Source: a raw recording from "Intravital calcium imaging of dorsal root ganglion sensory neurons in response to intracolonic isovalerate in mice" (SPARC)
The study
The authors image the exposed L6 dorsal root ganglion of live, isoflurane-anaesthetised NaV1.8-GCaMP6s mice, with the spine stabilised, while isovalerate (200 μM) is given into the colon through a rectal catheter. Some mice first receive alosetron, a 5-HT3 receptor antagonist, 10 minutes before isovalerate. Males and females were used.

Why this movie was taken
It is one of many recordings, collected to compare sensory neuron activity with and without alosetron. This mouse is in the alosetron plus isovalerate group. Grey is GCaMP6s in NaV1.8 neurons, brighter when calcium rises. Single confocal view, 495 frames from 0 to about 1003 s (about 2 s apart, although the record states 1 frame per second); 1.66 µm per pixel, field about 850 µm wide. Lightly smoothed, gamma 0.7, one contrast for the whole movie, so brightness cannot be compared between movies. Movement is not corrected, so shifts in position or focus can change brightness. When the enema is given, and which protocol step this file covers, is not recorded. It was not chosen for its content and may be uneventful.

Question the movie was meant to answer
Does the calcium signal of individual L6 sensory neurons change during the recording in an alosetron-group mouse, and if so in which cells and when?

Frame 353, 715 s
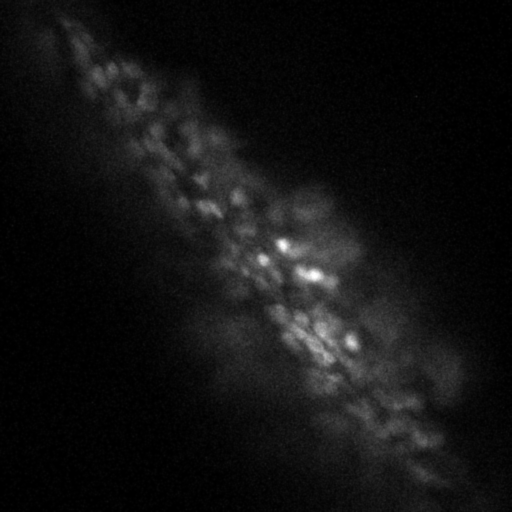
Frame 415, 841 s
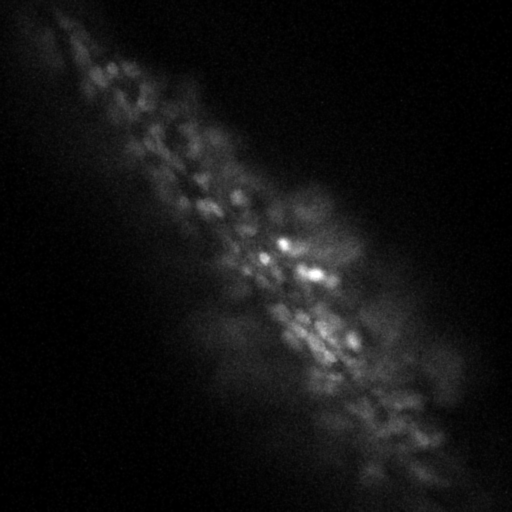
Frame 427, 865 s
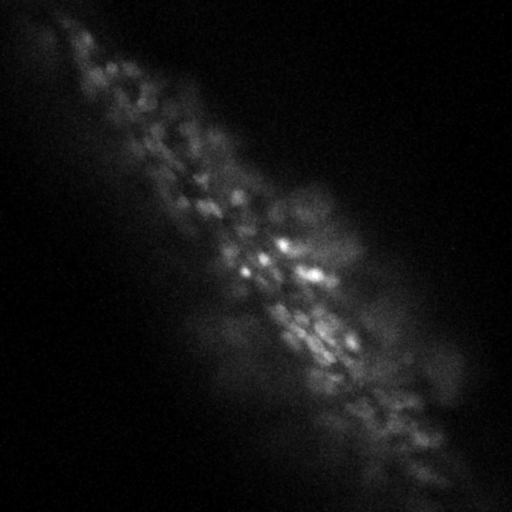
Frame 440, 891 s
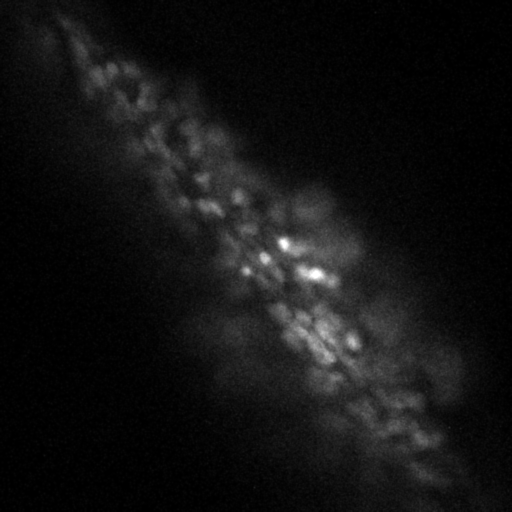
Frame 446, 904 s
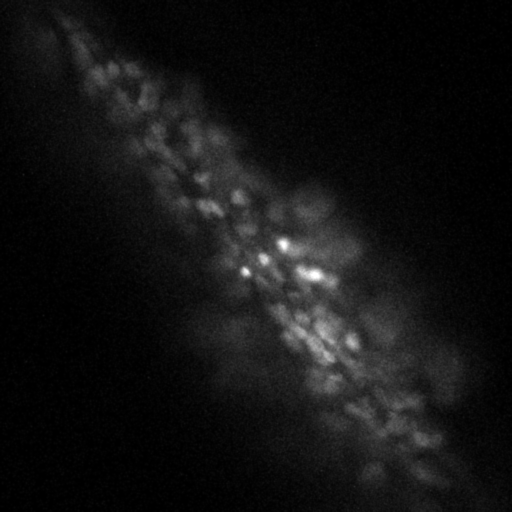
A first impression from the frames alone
Two distant sensory neurons share several prolonged active periods, and the small soma often leads. Seen: both cells are active near 656-660 s, through 812-860 s and at 899-910 s, while cells between them stay level. The small soma peaks or starts first in the early episodes (656 before 660 s; 812 before 822 s), and the two jump within one frame of each other at 899-901 s. Both produce long plateaus, unlike the 4-8 s bursts of most other cells. The far-end cell also fires alone at 782 s and, largely, at 989 s. Inference: they may innervate neighbouring or overlapping fields in one organ and be driven by the same slow contraction or distension. The lead could be a lower threshold or a travelling stimulus. Direct somatic coupling over 320 µm is unlikely, since known coupling in this ganglion type is mainly between neighbours. The solo events argue against an optical artefact common to both places.

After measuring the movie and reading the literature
Two distant sensory neurons share active periods
In the sensory ganglion of one anaesthetised mouse, two nerve cells about a third of a millimetre apart were active together in three periods, and distant cell pairs did the same in two of five other mice examined, but what drove them together was not recorded.

What goes against the finding comes first. The cause cannot be tested: no pressure, motility, enema time or tracer was recorded. There are only three shared onsets, and onset coincidence alone is not significant within the late part of the movie, when both cells are active (p=0.077 within five frames, 0.24 within one). One late best-pair version also fails (p=0.49), as does the rising-phase version (p=0.07).

What is seen: a blurred neuron at the far end of the ganglion (F) and a dim small soma 324 µm away (A) are quiet until about 640 s. They then share three periods, near 655-660 s, 812-865 s and 901-909 s, with a common second peak at 852-854 s. All 3 A onsets and 3 of 6 F onsets lie in these periods; F is alone, or nearly so, at 686, 782 and 988 s.

The sustained match is stronger than the onset match. r is 0.70, the highest of all pairs, with best-pair p=0.007-0.02 over the movie and 0.037 for late, repeatedly active cells. Searching every distant pixel for F's best partner returns A, and none of 236 whole-movie or 86 late shifts reaches it; dropping any one episode leaves r at 0.57 or more.

Could handling of the data have made this? The movie is a single plane, so projection is not involved. Smoothing over about a frame cannot create links over 324 µm. Displacement and sharpness do not follow either trace, and A's increase stays local. Axial movement is judged only through sharpness.

The reader's lead holds in two of four episodes, and intervening cells are not all silent. A wider group is not established: four onsets at 902 s equal the median shuffled maximum.

Distant co-activation is significant in 2 of 5 other movies, and not in 3. The tightest case is in a male alosetron mouse: 9 of 9 onsets of one soma fall within three frames of onsets in another, 347 µm away.

The likeliest cause, inferred at about 50%, is a shared slow stimulus reaching afferents of one tissue. In the nearest paper I opened, PMC6513768, L6 colorectal afferents are mostly scattered, so such partners should often be far apart. Chance overlap (about 25%) and back-firing from the spinal cord remain live. Clustered firing after injury concerns adjacent cells.

What is left as new is modest: distant co-activation in an intact ganglion with no marked stimulus. The parent paper could not be read.

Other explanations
1. Chance overlap of two cells that both began firing after about 640 s, about 25%. For: only 3 shared onsets; late-only onset test p=0.077-0.24; one late best-pair version p=0.49. Against: 0/86 late shifts in the pixel search and survival of dropping any episode; best-pair p=0.037; repeats in 2 of 5 movies.
2. Spinal back-firing (dorsal root reflex), about 12%. For: dorsal horn bursts related to afferent back-firing in mouse slices. Against: inference that 40 s plateaus and 4-10 s offsets fit poorly. Not testable here.
3. Ganglion-level cause (vessel movement, coupling, satellite glia), about 8%. Known clustered firing concerns adjacent cells after nerve injury; these are 324 µm apart. Not testable here.
4. Motion, focus or scattered light, about 5%. Against: checks. Axial movement is judged only through sharpness.
5. Isovalerate or alosetron effect: enema time is not recorded; cannot be tested.

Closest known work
Nearest, PMC6513768 (opened, passages): ex vivo mouse colorectum with L5-S1 DRG, GCaMP6f; 90.8% of colorectal afferents in L6, most classes scattered. Same: scattered L6 afferents respond to one organ stimulus. Differs: imposed stimulus, ex vivo. Left as new: co-activation without a marked stimulus, in vivo, in an uninjured ganglion.
PMC12140901 (opened, passages): clustered firing of adjacent DRG neurons after nerve injury, in vivo. Same: spontaneous synchrony. Differs: adjacent, injured.
PMC9539274 (opened, passages): synchronous dorsal horn bursts and afferent back-firing in slices; rival mechanism.
PMC6625980 (opened, passages): spontaneous DRG transients in mice; nothing on distant pairs in the passages read.
PMC9330736 (opened, passages): glia-neuron signalling in DRG; cites Kim et al. 2016 on coupled activation (not opened).

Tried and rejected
- First candidate for the small soma (283,309): did not follow F.
- Script error, rerun.
- Ganglion-wide synchrony at 902 and 942 s: 4 and 5 ROI onsets against a shuffled maximum of 4 (median) and 6 (95%). Rejected.
- Membership of soma 384,336: found through the correlation map, r 0.43, best-pair p 0.73. Suggestive only.
- General lead of the small soma: rejected.
- My earlier count of 13 ensemble onsets in JCAN-7-1-193 came from a four-ROI mean; at 216 and 279 s (frame indices) one or more members are silent and soma 368,392 joins only late. Replaced by the paired count, 9 of 9.
- Same-soma duplicates and start-of-movie decay pairs in other movies were not counted.

